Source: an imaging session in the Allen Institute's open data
# Ten motor cortex neurons were made to fire together, and an eleventh did not learn to follow

During a minute of rest, twenty neurons in a mouse's motor cortex went their separate ways. Once the task began, ten of them lit up together every few seconds, always for 1.6 seconds, 182 times in under fifteen minutes. The mouse could earn water only during these bursts, and earned it fastest when an eleventh neuron joined in.

The session is listed as ordinary single-neuron conditioning. The traces show something rarer: almost certainly, a group of cells was being stimulated with light while the mouse was rewarded when another cell followed them. That cell followed only weakly, and its response never grew. The clearest change was in the ten driven cells, which nearly stopped firing on their own.

## The circuit and the experiment

The cells lay 125 µm deep in primary motor cortex, near the top of layer 2/3, in a five-month-old female mouse. Excitatory neurons in this layer excite one another and recruit inhibitory neurons that damp the whole neighbourhood. Here they expressed the calcium indicator jGCaMP8s, which brightens when a cell fires. Activity is given below as percent brightening above a cell's baseline. The mouse had also been injected with a virus carrying ChRmine, a light-gated channel that lets a focused laser excite chosen cells.

In the standard task, a tone starts each trial and the activity of one "conditioned neuron" moves a water spout toward the mouth. Mice typically improve within minutes, and the conditioned neuron roughly doubles its activity by the fortieth trial. Stimulating groups of ten cells before and after such learning reveals changes in local connectivity (Daie et al., 2026, bioRxiv preprint).

In this session the spout needed about 13 steps to travel 6 mm. It arrived in all 83 completed trials, and the mouse collected water in 80. The twenty hand-picked cells fall into three groups: ten driven cells, the conditioned neuron and nine bystanders. All measurements below come from this one session, and the mouse's earlier training is unknown.

## 1. Ten independent cells were driven in lockstep

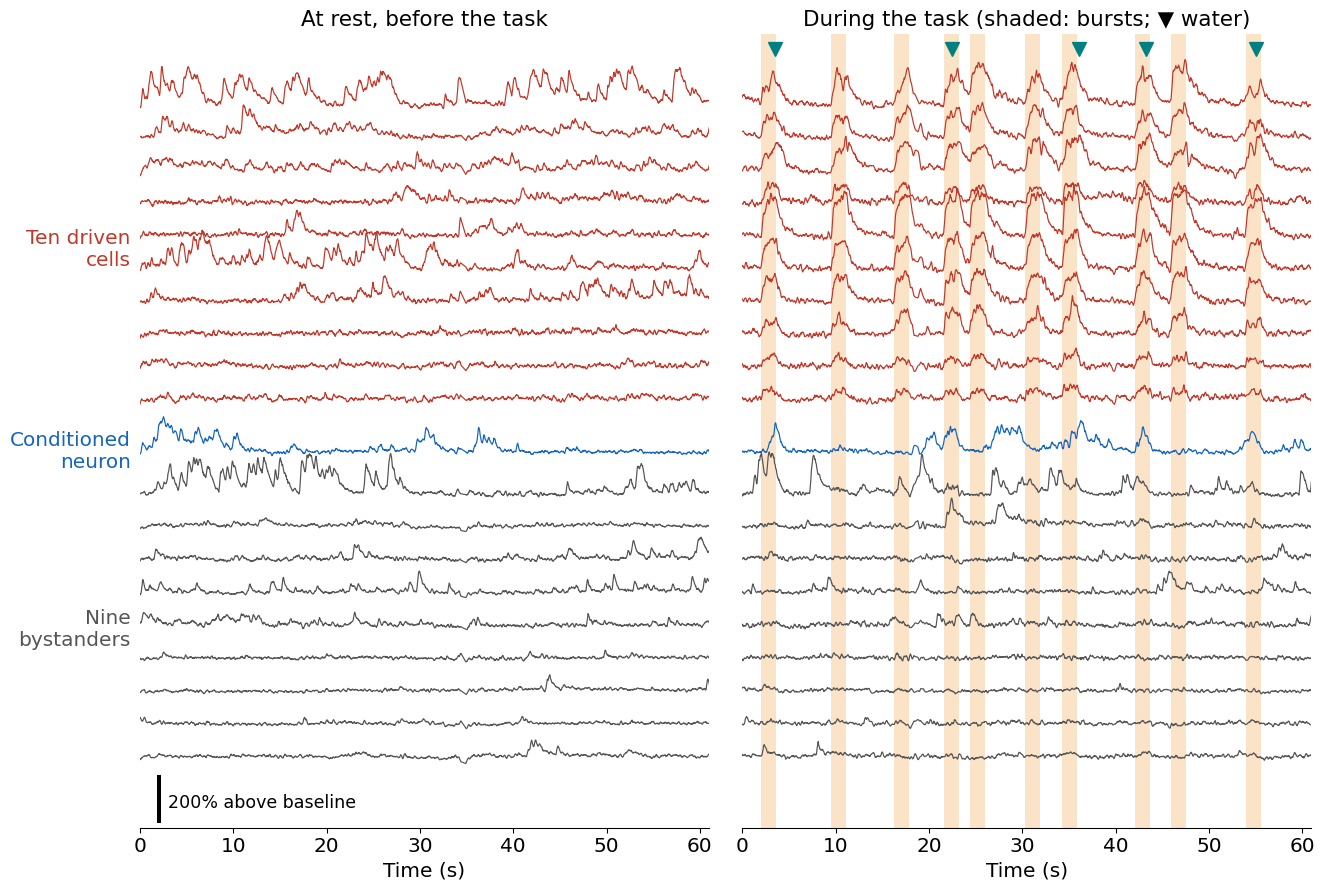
*The same twenty cells during a minute of rest and a minute of the task.*

At rest, the average correlation between pairs of the ten cells was 0.04. During the task it was 0.81. A given cell took part in 99% of bursts on average, and all ten took part in 93%. Their plateaus ranged from 43% to 167% above baseline.

Bursts began 1.9 to 8.1 seconds apart, and one interval did not predict the next. They came whether the mouse was waiting or drinking. A fixed duration, fixed membership and evenly scattered intervals point to a machine's schedule. The rig's control routine is also labelled as one that triggers stimulation. No record of the stimulating laser was available, so photostimulation remains an inference, though a strong one.

Stray light or brain movement would explain the bursts poorly. The ten cells took 0.1 to 0.4 seconds to reach half their plateau and 0.13 to 0.87 seconds to fall by half afterwards, each at its own pace, as calcium signals do. The other ten cells showed nothing comparable. The ten are also distinct cells, since duplicates would have been correlated at rest.

## 2. Between bursts, the driven cells fell almost silent

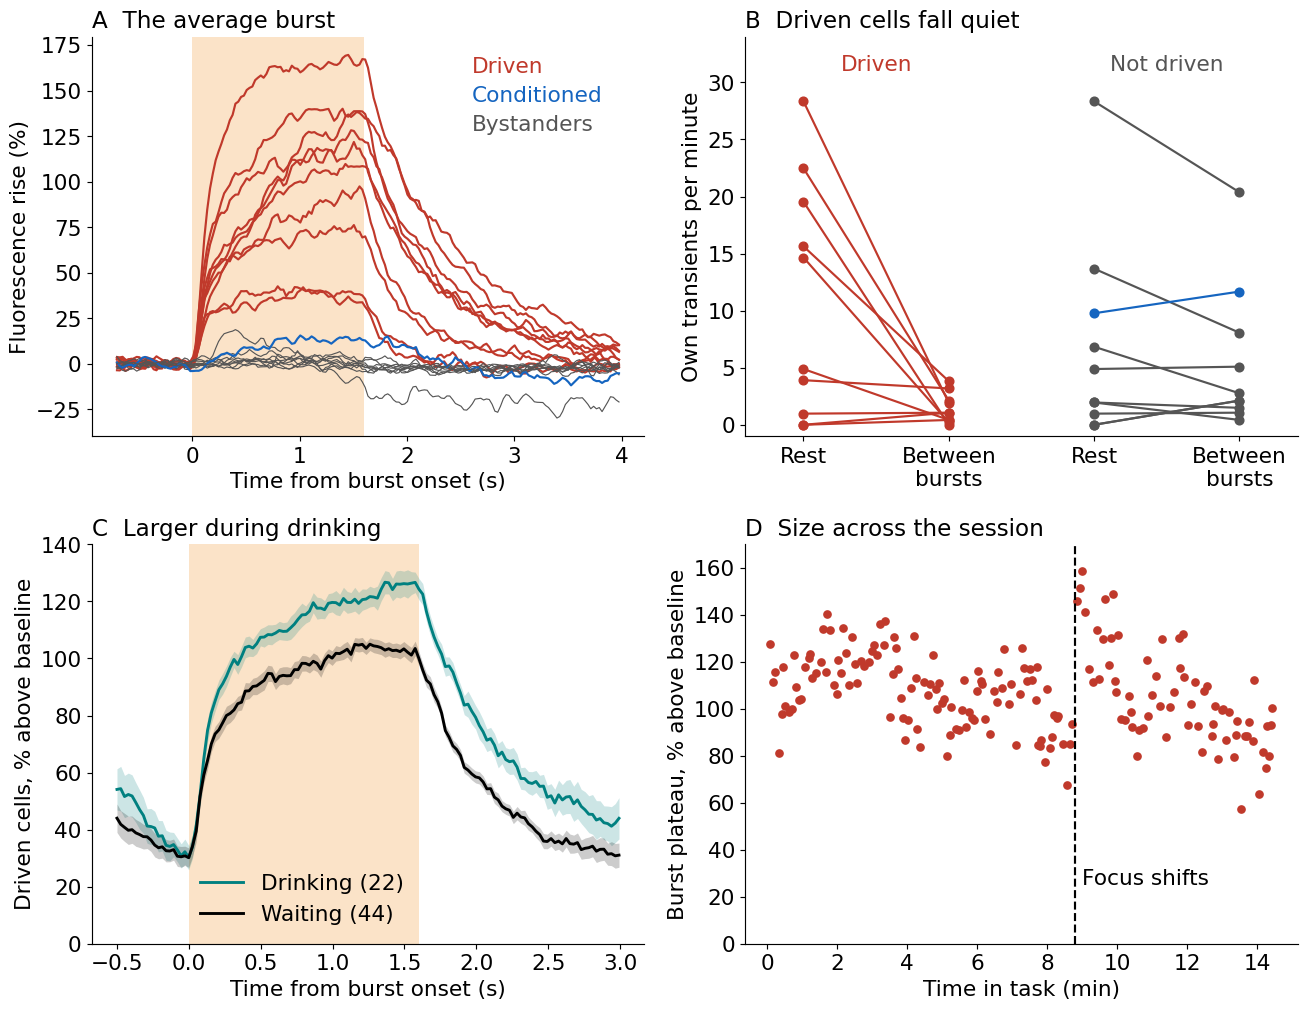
*A: each cell's average over 42 well-separated bursts; one bystander's late dip comes from bursts that ended in drinking. B: each cell's rate of self-generated transients. C: the driven group's response in two behavioural states, after similar intervals; bands are standard errors. D: the group's plateau in every burst.*

At rest, the driven cells were the livelier half of the sample. They averaged 11.0 calcium transients per minute, counting rapid rises of at least 30%. In the gaps between bursts they averaged 1.4, a fall of 87%. One cell went from 28 per minute to 2, and another from about 20 to none in nearly five minutes of gaps.

The ten undriven cells, measured in the same gaps, went only from 6.8 to 5.5 per minute. Among cells that were clearly active at rest, the seven driven ones typically kept a tenth of their rate and the five undriven ones about seven tenths (p = 0.02). The picture was dimmer during the task, but by 30% in both groups, so poorer visibility does not explain the contrast.

The quiet was established within the first few minutes and lasted through the longest gaps. Five to eight seconds after a burst began, when its fluorescence had faded, the rate was still only 1.8 per minute.

A plausible cause is a brake within each cell. Trains of spikes leave cortical pyramidal neurons with a slow hyperpolarization, carried partly by calcium-activated potassium channels (shown in layer 5 by Roshchin et al., 2020, Scientific Reports). Cells driven for a third of the time might never recover from it. Such a brake would block weak natural inputs while strong light still broke through. In brain slices, repeated co-activation leaves layer 2/3 cells persistently more excitable (Alejandre-García et al., 2022, eLife). If that happened here, it was hidden while stimulation continued.

There is a serious rival. An imaging laser can itself weakly activate this kind of light-gated channel (Russell et al., 2026, Neurophotonics, studying a different one). The driven cells' resting activity may have been inflated that way, then lost as the channels desensitized or as imaging switched to the task's slower, dimmer scan. The resting sample is also just one minute long, taken eight minutes before the task.

## 3. The burst was brighter during drinking, perhaps through a shift in focus

Bursts that began during drinking reached 123% above baseline. Bursts that began while the mouse waited for the spout, after similarly short intervals and from a similar starting level, reached 103% (22 and 44 bursts, p < 0.001). Nine of the ten cells leaned this way. Allowing for elapsed time and measured brain position left a gap of about 13 points.

The bursts were very sensitive to depth, however. Near the ninth minute the focus shifted by an estimated 3 µm, and the plateau jumped from 89% in the preceding minute to 135% in the next. Drinking reproduced that jump in miniature. The cells that gained most from the focus shift also gained most from drinking (correlation 0.80), and the one cell that dimmed with the shift also dimmed during drinking. Allowing for this pattern and for elapsed time left only about 8 points.

Licking may therefore nudge the cells into better focus, although the rig's slow readout of brain movement did not show this clearly. Any remainder could be neural. The undriven cells were quietest during drinking, and one guess is that a quiet network supplies less inhibition, so the same light yields more spikes.

The previous burst mattered little. During waiting, the plateau was 104% whether the last burst had begun under three seconds or over five seconds earlier, although leftover calcium or a saturating indicator could hide some fatigue. Across the session the plateau slipped from 115% in the first third to 100% in the last. Measured focus and brain position did not account for this slip, so the channels may have been desensitizing or the cells tiring. The group was still being driven hard when the session ended.

## 4. The conditioned neuron counted only when it rose with the group

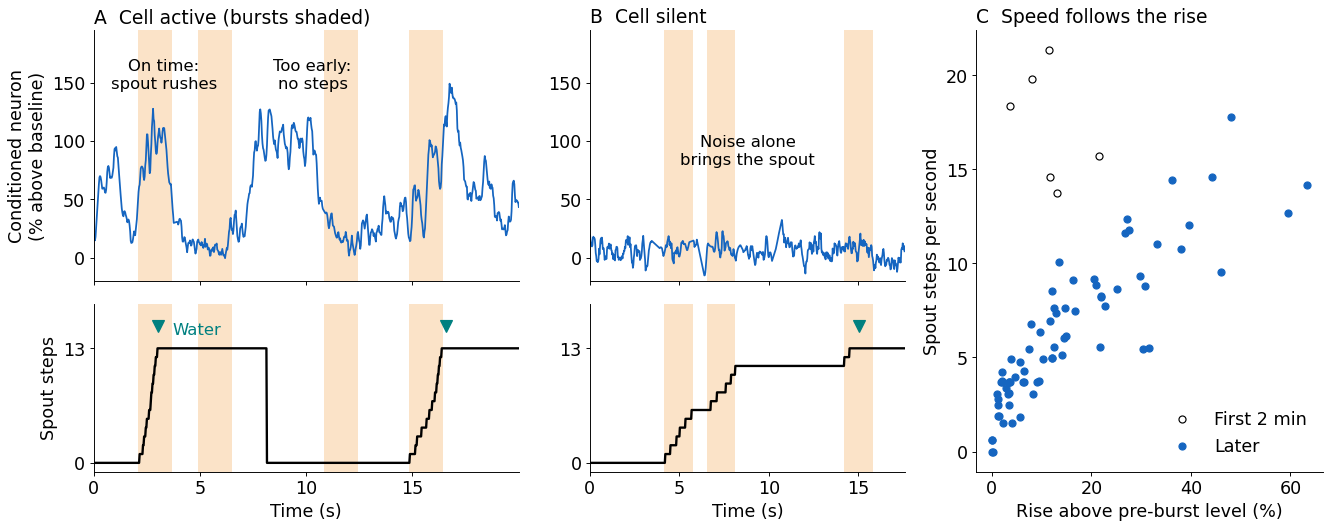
*A and B: the conditioned neuron and the spout's progress in two stretches of the task. C: spout speed in 79 well-sampled bursts.*

The reward rule has to be inferred from the spout. Of 1,249 spout steps, 1,248 fell within a burst or at its edges, windows that covered 37% of the session. The rig's control pulses typically began about 40 ms after the driven cells started to brighten.

Within a burst, the spout's speed followed how far the conditioned neuron rose above its own level just beforehand. The rank correlation was 0.80, or 0.91 leaving out the first two minutes, when an apparently easier setting let the same rise move the spout about three times faster. The cell's absolute brightness predicted speed less well (0.54), and no other cell's rise reached 0.5.

Timing therefore mattered more than the amount of firing. When the cell rose clearly during a burst, the spout made 10 steps per second. When it was already active and then faded, the spout made about 2. Firing between bursts earned nothing. The rule seems designed to reward the influence of ten cells on one, but any well-timed rise counted, whatever its cause.

The rule also leaked. With the cell silent, small fluctuations in its signal still produced about 4 steps per second, enough to finish a trial in roughly three bursts. After the easy opening minutes, 13 of 65 trials were completed without the cell reaching 30% above baseline in any burst. They took a median of 9.6 seconds, against 5.6 for the rest. The high success rate is thus no evidence of learning.

## 5. The burst barely spread to the other cells

Averaged over the burst, the driven cells brightened by 79% relative to the moment before. The conditioned neuron brightened by 5.5%, a small effect but more than at randomly shifted times (p about 0.01) or at burst-free moments in the same stage of a trial. Three bystanders rose reliably by 2 to 3%, though two of them hardly ever fired, so their rise may be background glow. The remaining six showed no clear change.

The conditioned neuron's response was erratic. It rose by more than 20% in 23% of bursts and fell by as much in 12%. Stronger bursts did not bring stronger responses (correlation −0.01).

Weak spread agrees with other work. In motor cortex, stimulating ten cells tends to excite neighbours within about 60 µm and has weak, often inhibitory effects farther away. Cells that are naturally correlated with the stimulated group respond slightly more (Daie et al., 2026). This conditioned neuron had almost no correlation with the group in the minute of rest (0.03), a faint hint that it had little connection to build on. Its distance from the group is unknown.

Even the 5.5% need not be synaptic. Bursts usually set the spout moving, and the mouse reacted: its brain shifted by about 1.2 µm during such bursts, but not in the eleven waiting-period bursts in which the spout barely moved. In 24 bursts that came while the spout was parked, the cell's response could not be told from zero, but its standard error of 4% is too large to decide the matter. Local synapses, the sensation of the approaching spout and glow from nearby processes of the driven cells could all contribute.

## 6. Eighty rewards did not strengthen the response

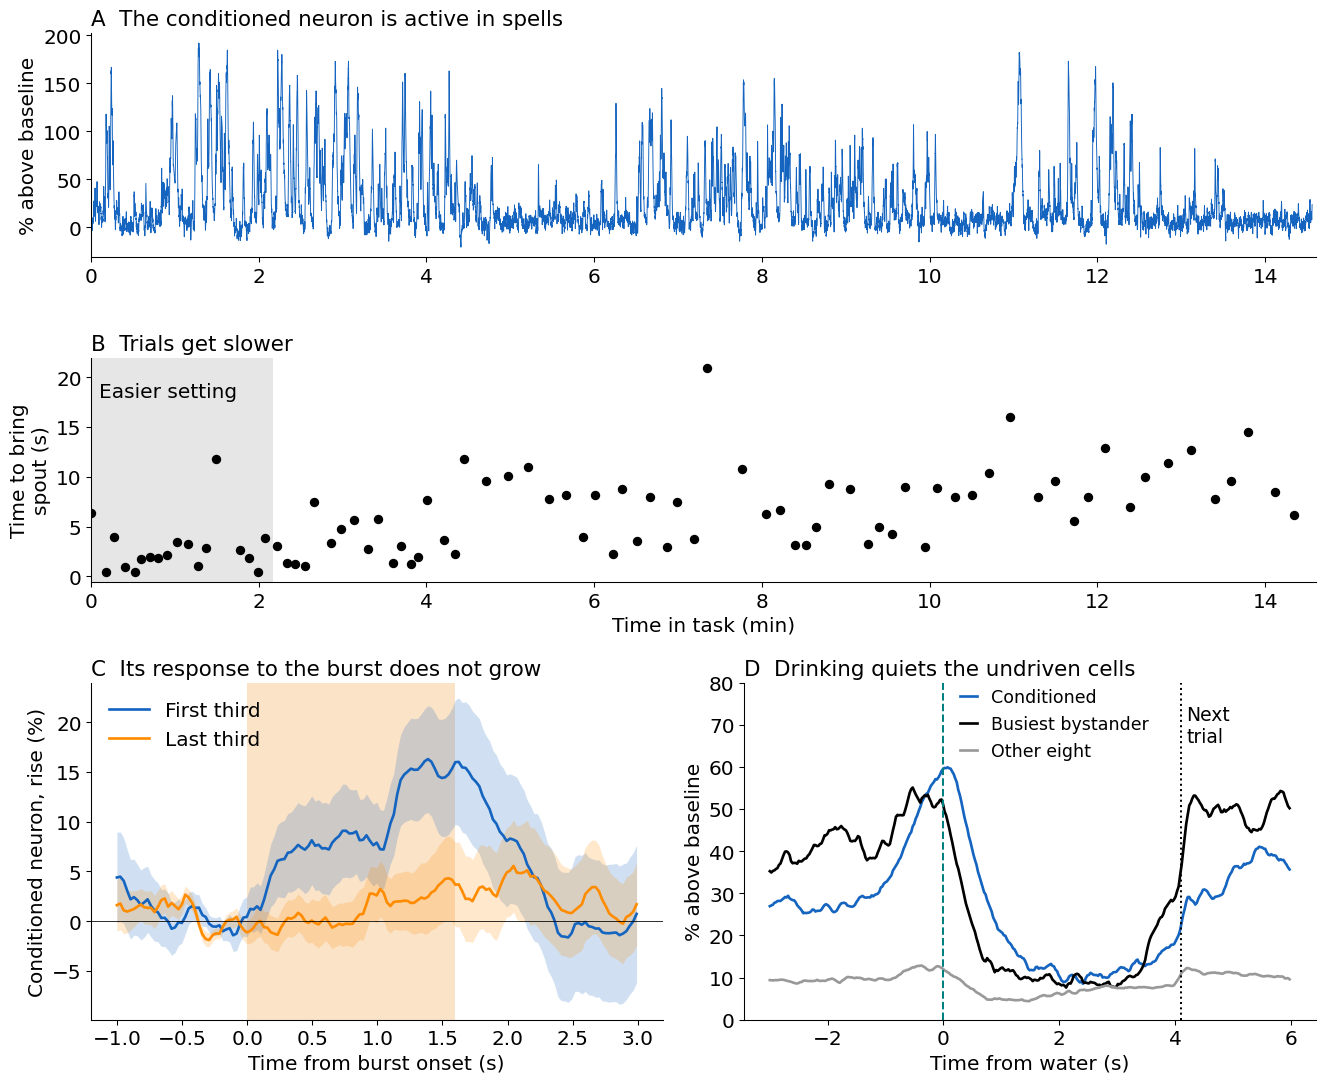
*A: the conditioned neuron through the whole task. B: each trial's duration. C: its average response to bursts, with standard errors. D: undriven cells around the moment of reward.*

If reward had strengthened the path from the group to the conditioned neuron, its response should have grown. It was 10.2 ± 3.7% (mean ± standard error) in the first third of the session, 5.0 ± 3.2% in the second and 1.2 ± 2.2% in the last. The decline is only marginally reliable (p about 0.05), but there is no hint of growth. Nor did a large response in a rewarded burst predict a larger one in the next trial (correlation −0.10, 74 pairs).

The fading need not mean a weaker connection, because the cell became less active overall, dropping from 19 transients per minute to 8. Its activity came in spells, with two complete silences of about a minute late in the session. It had not simply drifted out of focus: its baseline dimmed by only 7%, and its largest late transients nearly matched its early ones. The busiest bystander declined much less, from 20 to 16 per minute.

Trials slowed accordingly. Once the easy opening was over, the median time to bring the spout was 3.1 seconds. It grew to 6.6 seconds in the middle third and 8.8 in the last. Waning thirst probably contributed near the end, when licks in the three seconds after reward fell from 21 to 13. But the slowing began around the fifth minute, while licking was still vigorous.

Viewed around rewards, the cell looks well trained, climbing to nearly 60% above baseline just as water arrives. Much of that ramp is selection, because a rise in this cell is what tends to finish a trial. The cell rose 15% in bursts that completed a trial and fell 7% in waiting-period bursts that did not.

Why learning failed is a matter of guesswork. Silence was rewarded too, at a cost of only four seconds. A general increase in firing, which solves the standard task, would help less here because it also raises the level the cell must exceed. And the mouse may not have sensed the bursts themselves. In barrel cortex, trained mice need about 14 stimulated pyramidal neurons to detect stimulation (Dalgleish et al., 2020, eLife), slightly more than the ten seen here, though unrecorded cells may have been driven too.

## 7. The rhythm of the trial moved the undriven cells more than the bursts did

The conditioned neuron produced 18 transients per minute while the mouse waited and 4 while it drank. The busiest bystander fell from 25 to 6. Only these two cells were clearly quieted. The other eight dimmed by 2 to 7 points, about as much as the background they all share, and one of them produced no fewer transients during drinking.

Activity returned when the spout withdrew and the tone sounded, about four seconds after the water. At trial starts free of bursts, the busiest bystander rose by 36% and the conditioned neuron by 12%, about twice its response to the group. Six other bystanders rose by 3 to 8%. Sound, spout withdrawal and the end of licking came too close together to separate.

Five bystanders were nearly silent at rest and between bursts, with about two transients per minute or fewer. Their small, shared swings probably reflect the surrounding mesh of axons and dendrites more than their own spikes.

One guess is that a broad input tied to waiting, posture or arousal engages this patch of cortex at each trial's start and withdraws during drinking. Whatever its source, the conditioned neuron followed this rhythm. Ten cells in the same patch, firing hard and together with reward on offer, gained no detectable added hold on it in a quarter of an hour. Whether a better-connected cell, a stricter rule or more days of training would change that is beyond what this session can show.

